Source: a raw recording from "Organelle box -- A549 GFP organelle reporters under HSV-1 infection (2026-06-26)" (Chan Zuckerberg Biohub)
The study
Live A549 human lung adenocarcinoma cells, each well carrying one GFP-tagged organelle marker, are left uninfected or given mCherry-tagged herpes simplex virus 1 (HSV-1) at MOI 3 and imaged by spinning-disk confocal.

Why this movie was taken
It is one of 32 infected fields (wells B4 and C4) filmed with this marker, alongside 9 uninfected fields (well A4); it was not chosen for what it shows. Top left: GFP-tagged ACTB, marking the actin cytoskeleton, as a maximum projection that may not span the full cell depth. Top right: label-free phase, reconstructed from brightfield, one plane. Bottom left: the virus's mCherry, which fills infected cells, one plane. Bottom right: Hoechst (DNA), one plane. Seven frames, at 0, 3, 6, 9, 12, 15 and 18 h after virus was added; 0.352 µm per pixel. Cells can move, divide or detach unseen between frames, and single planes miss material out of focus. Fluorescence is shown at gamma 0.7 with fixed contrast, and the brightest parts can saturate. Bleaching, drift and focus are not corrected. Fields of one well may overlap and are not independent replicates.

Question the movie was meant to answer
Over 18 h after virus is added, what, if anything, changes in the actin reporter, cell shape, viral mCherry and DNA stain, and when?

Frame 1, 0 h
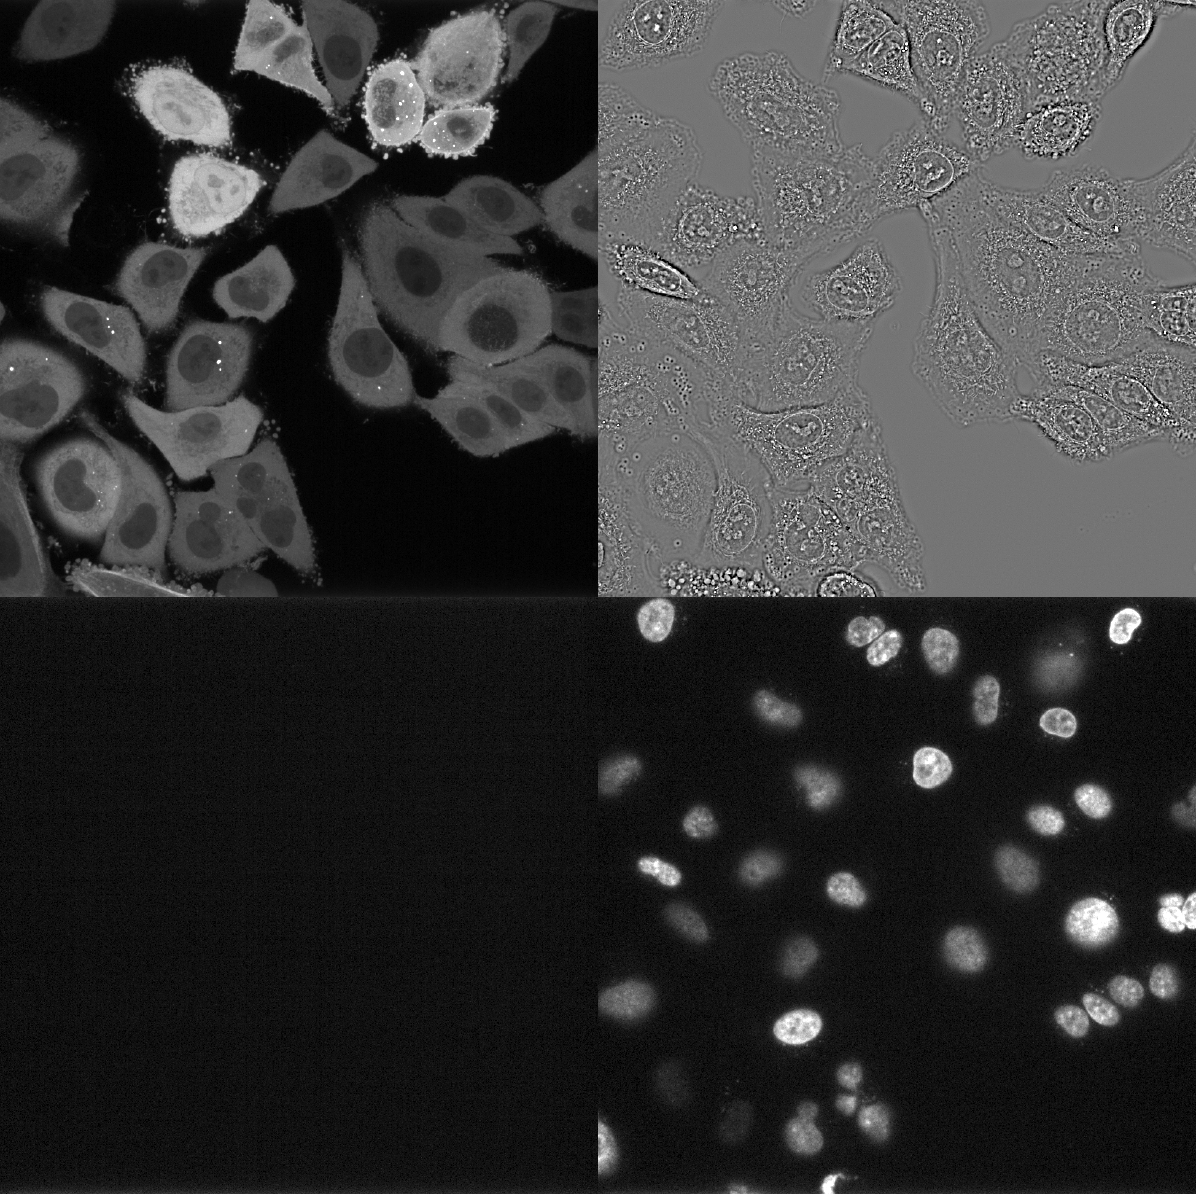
These A549 lung epithelial cells are still in their pre-expression state: virus has just been added, and no viral mCherry rises above background, as expected before any viral genome could have been transcribed and its reporter translated. Actin normally cycles between soluble monomers and filaments, which build the cortex, protrusions and stress fibres that keep the cells spread and attached. Here most ACTB-GFP is diffuse in the cytoplasm and lower in the nuclei, so much of the tagged actin is probably monomeric or in meshwork too fine to resolve. One cell at the field's lower edge shows distinct linear bundles and a knobbly border. Expression varies widely between cells; the brightest have small surface protrusions or blebs, and several cells hold compact puncta, perhaps actin aggregates or actin-coated vesicles. Since these exist at 0 h, they cannot be credited to viral gene expression.

Phase shows flat, spread cells in islands beside open substrate, with clear nucleoli. Hoechst shows mostly oval interphase nuclei with textured chromatin, a few lobed or clustered.

HSV-1 delivers its DNA to the nucleus and, in other work, builds replication compartments there, displaces host chromatin and rounds cells. At MOI 3, about 95% of cells should receive virus if infection is random, so the test is when each change appears, and in which cells.

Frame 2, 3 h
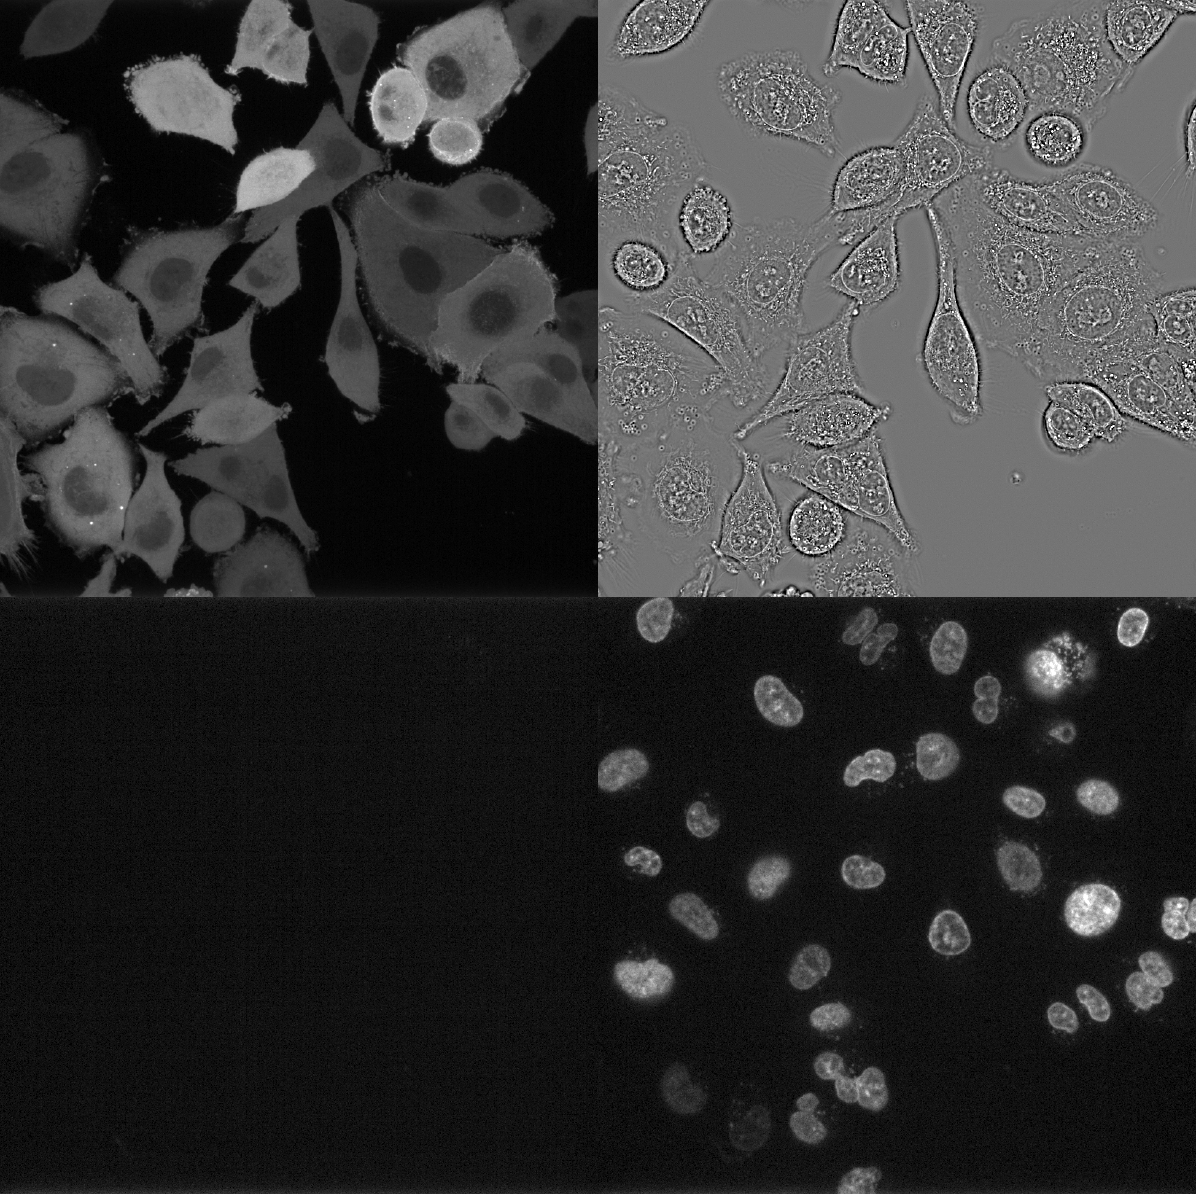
Many cells have reshaped their actin cytoskeleton before any viral mCherry is detectable. Some have pulled in: the cell bordering the open substrate is now a spindle on a thin tether, its neighbours taper into points, and gaps have opened between cells. Two bright ACTB-GFP cells, one dimmer cell and two with little or no ACTB-GFP have rounded; the dimmer one keeps a lobed nucleus without condensed chromosomes, so this is unlikely to be mitosis. Not all cells contract: one in the right-hand island has spread a ragged, actin-enriched edge. Local actomyosin tension and loss of adhesion probably drive the retraction, while actin assembly drives that edge.

Missing mCherry does not mean no infection, since entry signalling and immediate-early proteins can precede a detectable reporter. Uninfected fields from another well spread rather than retract over the same interval, so the contraction goes with infection, although a handling difference between wells cannot be excluded.

Bright actin puncta have fallen to about a third, whereas uninfected fields show no such consistent drop, so dispersal or turnover is probably also infection-linked. Hoechst nuclei show sharper edges, which uninfected nuclei do not. Retracting cells may lift their nuclei into focus, or chromatin may be starting to change, but no virus-like clearing is evident yet.

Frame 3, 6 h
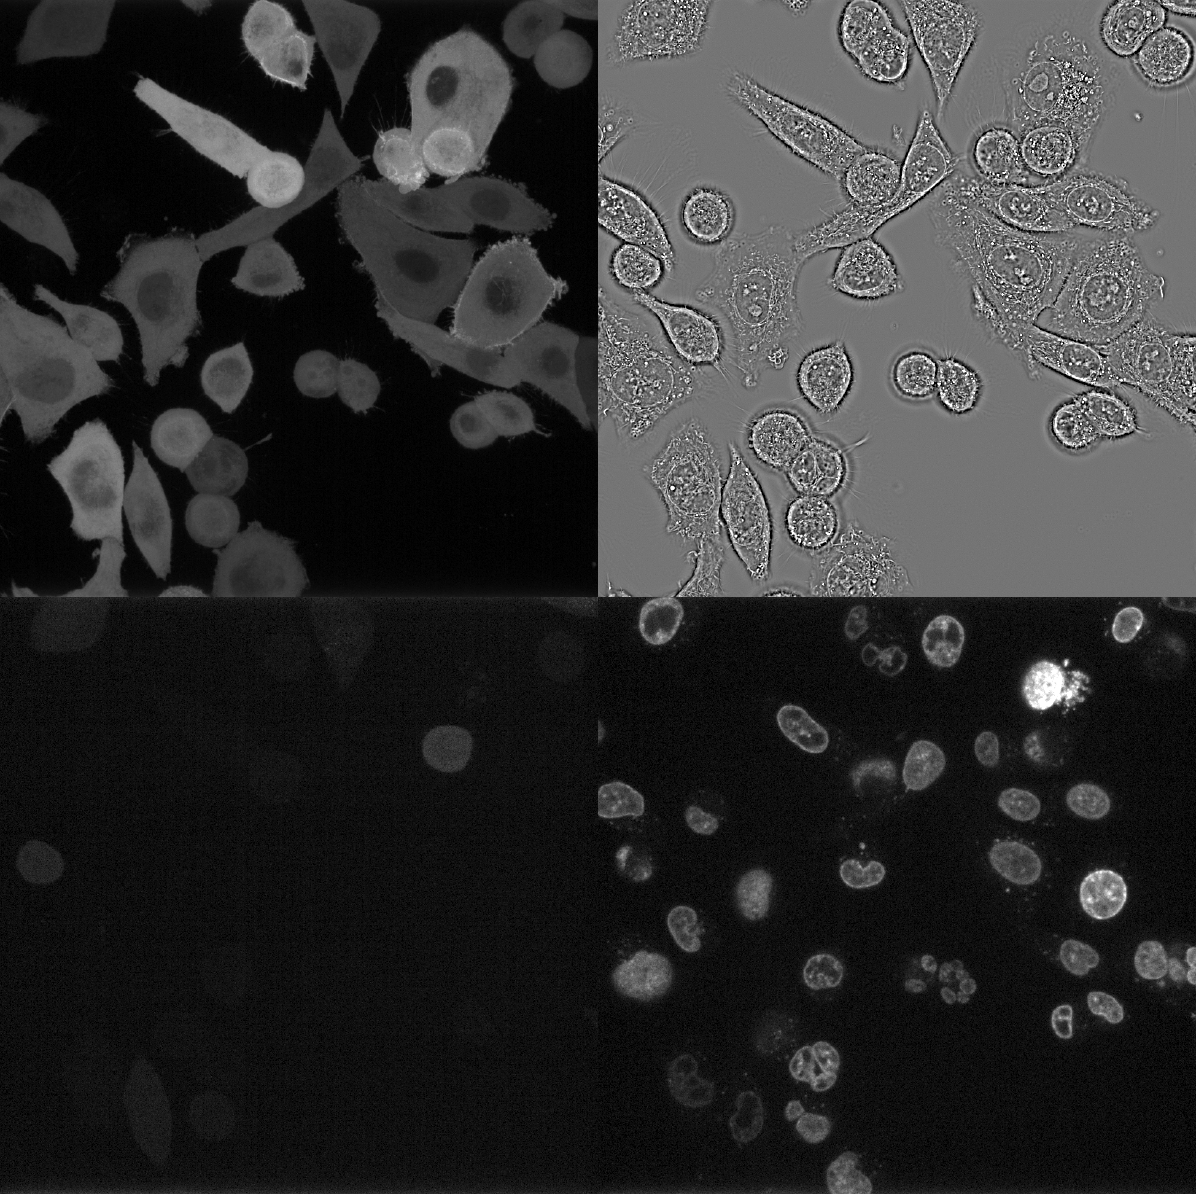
Infected cells have now begun detectable viral gene expression: between 3 and 6 h, mCherry appears in about nine cells, with several more barely above background. Among whole cells the strongest are two rounded ones, one the bright ACTB-GFP cell resting on a spread neighbour and the other with little or no ACTB-GFP. The lowest of three round cells in the lower cluster is weakly positive, but so are the flat cell at the upper corner, the tapered cell at the top edge and the lower spindle cell, so expression doesn't require rounding.

In those last three, Hoechst is brighter at the nuclear rim around dark internal areas, as expected if growing viral replication compartments push host chromatin aside, though no viral DNA is labelled here. One of two touching cells below the right-hand island already shows such clearing with barely detectable mCherry, so the reporter probably lags.

Contraction has spread: many more cells are round or spindle-shaped with thin retraction fibres, others stay flat, and bright actin puncta are nearly gone. Where the single-nucleus spindle stood at 3 h, two adjoining round cells each hold several small nuclear bodies, so it has probably divided without segregating its chromosomes properly. In other work the immediate-early protein ICP0 disrupts centromeres and causes premature division without segregation (PMC3447814), but ordinary mitotic error is possible.

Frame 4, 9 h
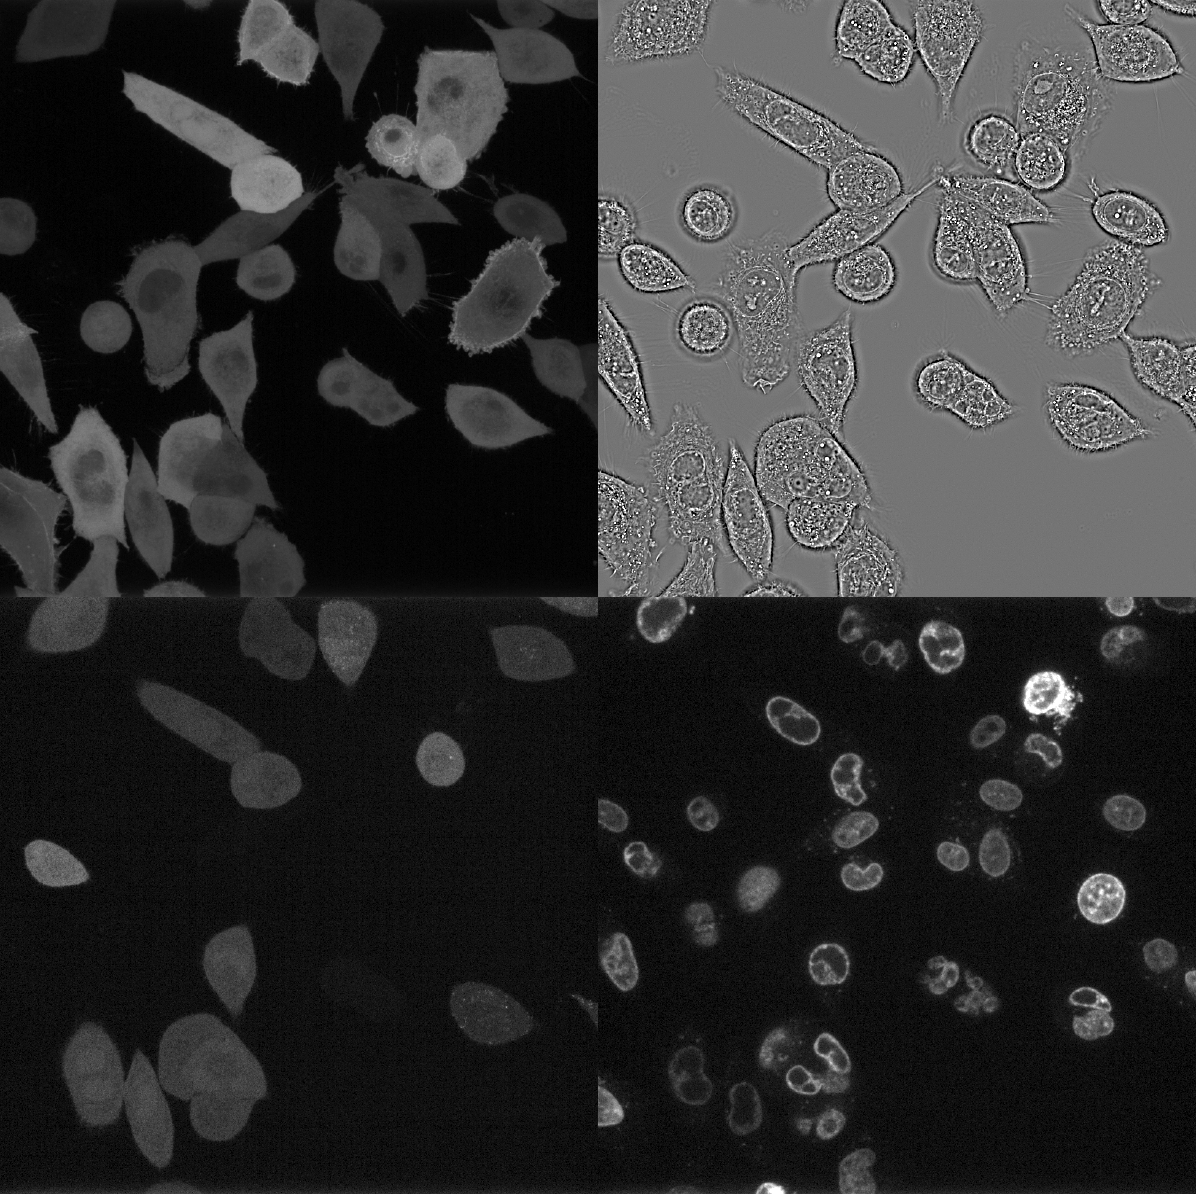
Viral gene expression has spread from about nine clearly positive cells to nearly twenty, and the early expressers have brightened. The left-hand spindle cell lacks ACTB-GFP yet is strongly mCherry-positive, while the brightest flat ACTB-GFP cell stays nearly dark, so this isn't GFP bleed-through.

Many expressing nuclei now show a Hoechst rim around dark interiors, whereas most mCherry-negative nuclei remain evenly textured. That match strengthens the case for replication compartments displacing chromatin, though they are unlabelled.

The two touching cells below the right-hand island have probably fused: two bodies with one nucleus each at 6 h are now one spindle outline with evenly spread mCherry and two abutting nuclei, one cleared and one still textured. HSV-1 carries its own fusion machinery, though cell fusion is rare without syncytial mutations (PMC5962101). The multinucleate pair now adjoins as one outline with several nuclear bodies, but its round member keeps its own edge, so overlap is likelier there.

Actin and shape do not follow expression so neatly. The lower trio of round cells has flattened again as its mCherry rose, so rounding is partly reversible. Meanwhile mCherry-negative cells of the right-hand island contract and separate, trailing retraction fibres, and their neighbour keeps a beaded, actin-rich border. Adhesion and actomyosin tension are probably still being adjusted in both groups.

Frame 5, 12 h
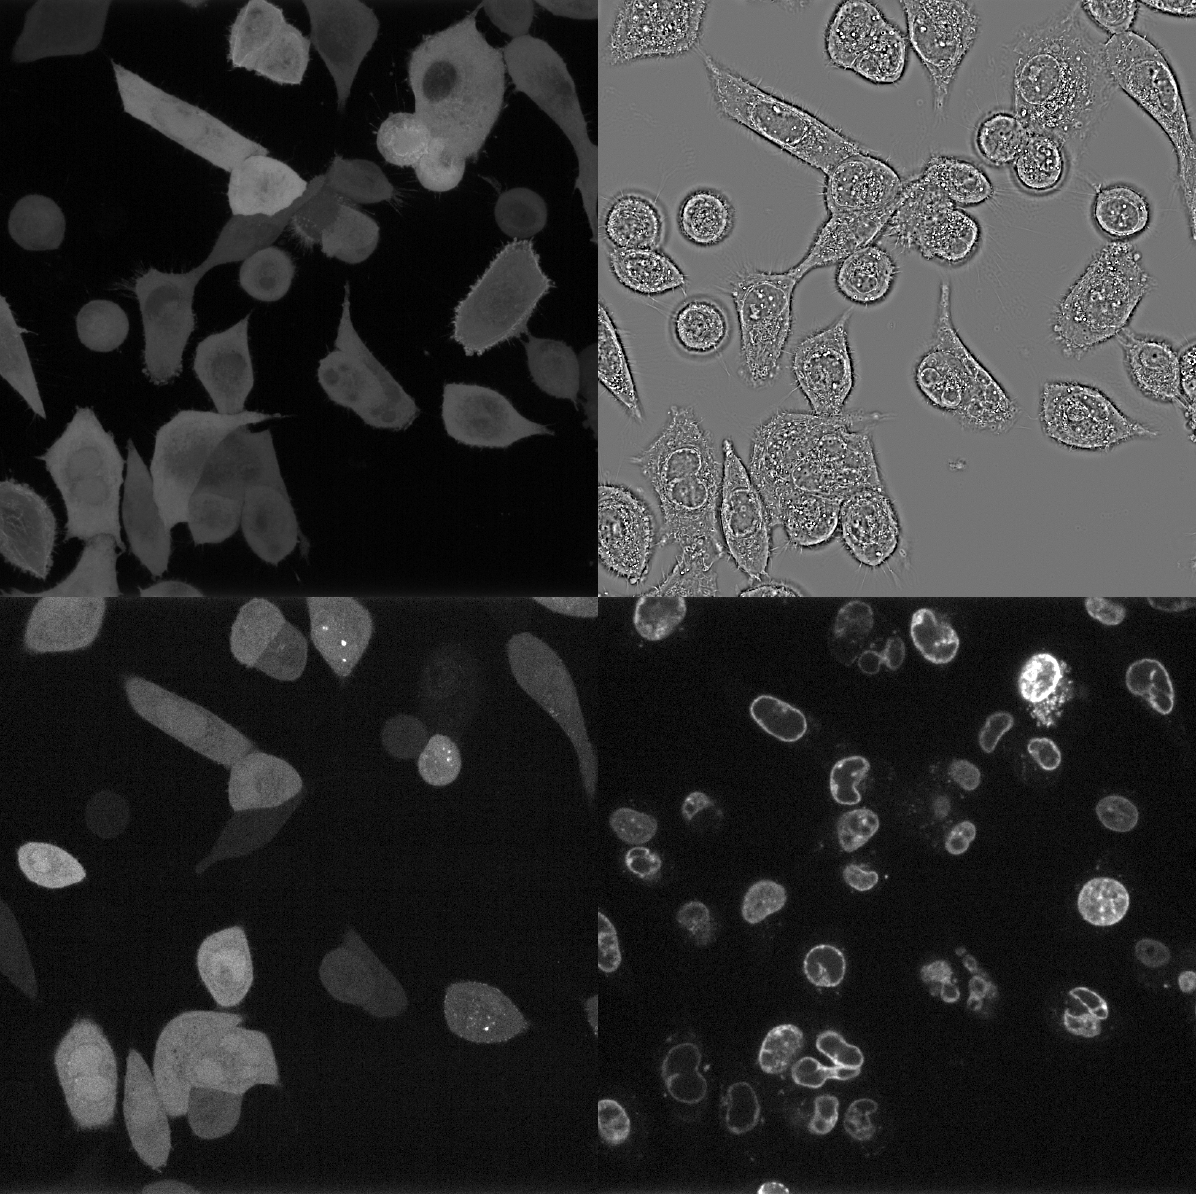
Infected cells are now well into viral gene expression: mCherry has risen in most early expressers, and weak new signal appears in the round left-hand cell, the round cell beside the brightest early expresser, the central spindle and, barely, the bright flat ACTB-GFP cell, while the multinucleate pair has risen from a trace. This staggered onset probably reflects differences in virus dose, uptake or cell state. In several lower cells mCherry is modestly higher over the nucleus than in the cytoplasm, by about 10–25%, perhaps because small free reporter enters and collects where chromatin has been cleared; the upper elongated cell's nucleus is now a nearly empty Hoechst rim. Compact mCherry puncta have brightened in a few cells, perhaps as aggregates or endolysosomes.

The upper pair shows a sharp mCherry step, so those cells have not mixed their cytoplasm. The binucleate cell that probably formed by fusion shows no such step.

Actin remodelling still varies. One expressing upper-right cell appears to have stretched into a long spindle, and one member of the multinucleate pair has extended a thin process past its rounder partner, which keeps its own edge and slightly higher mCherry. The right-hand island has compacted and its neighbour has rounded, both without clear mCherry. Contraction therefore still does not track reporter level.

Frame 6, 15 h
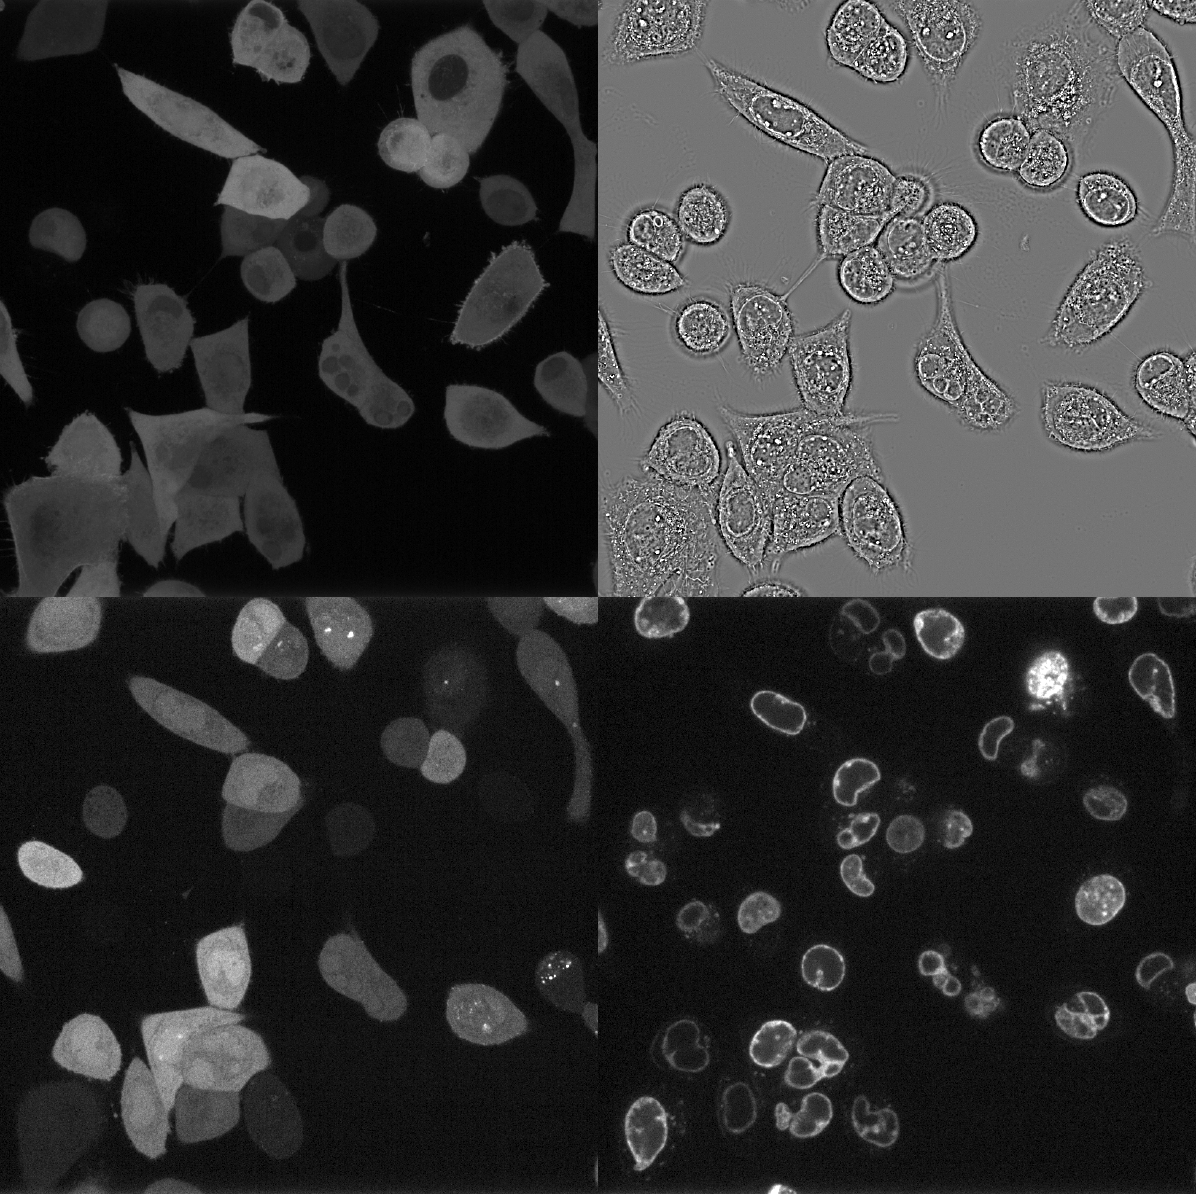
Viral gene expression is reaching late responders. The central spindle, the round left-hand cell and the multinucleate pair on the right have brightened. Weak mCherry is newly evident in a round cell of the compacted island, the lower-right cell of the lower cluster and the lower-left border cell. Chromatin clearing continues too: the lower-left border cell's nucleus now shows a Hoechst rim, while the cell with the beaded actin border stays mCherry-negative with an evenly textured nucleus, supporting the link to replication compartments.

Actin responds in opposite ways. The central spindle has pulled into a compact cell, leaving a thin straight fibre to its neighbour, and the elongated lower-left expresser has rounded. Yet the border cell beside it has spread widely as expression began, so early infection doesn't block spreading.

The right-edge cell has bright mCherry puncta but little diffuse reporter, perhaps endolysosomal uptake. In the multinucleate pair each lobe holds several nuclear bodies that exclude ACTB-GFP, some with Hoechst only at the rim, so these small nuclei probably also support viral replication. mCherry is now similar in both lobes, through matched expression or joining of the two.

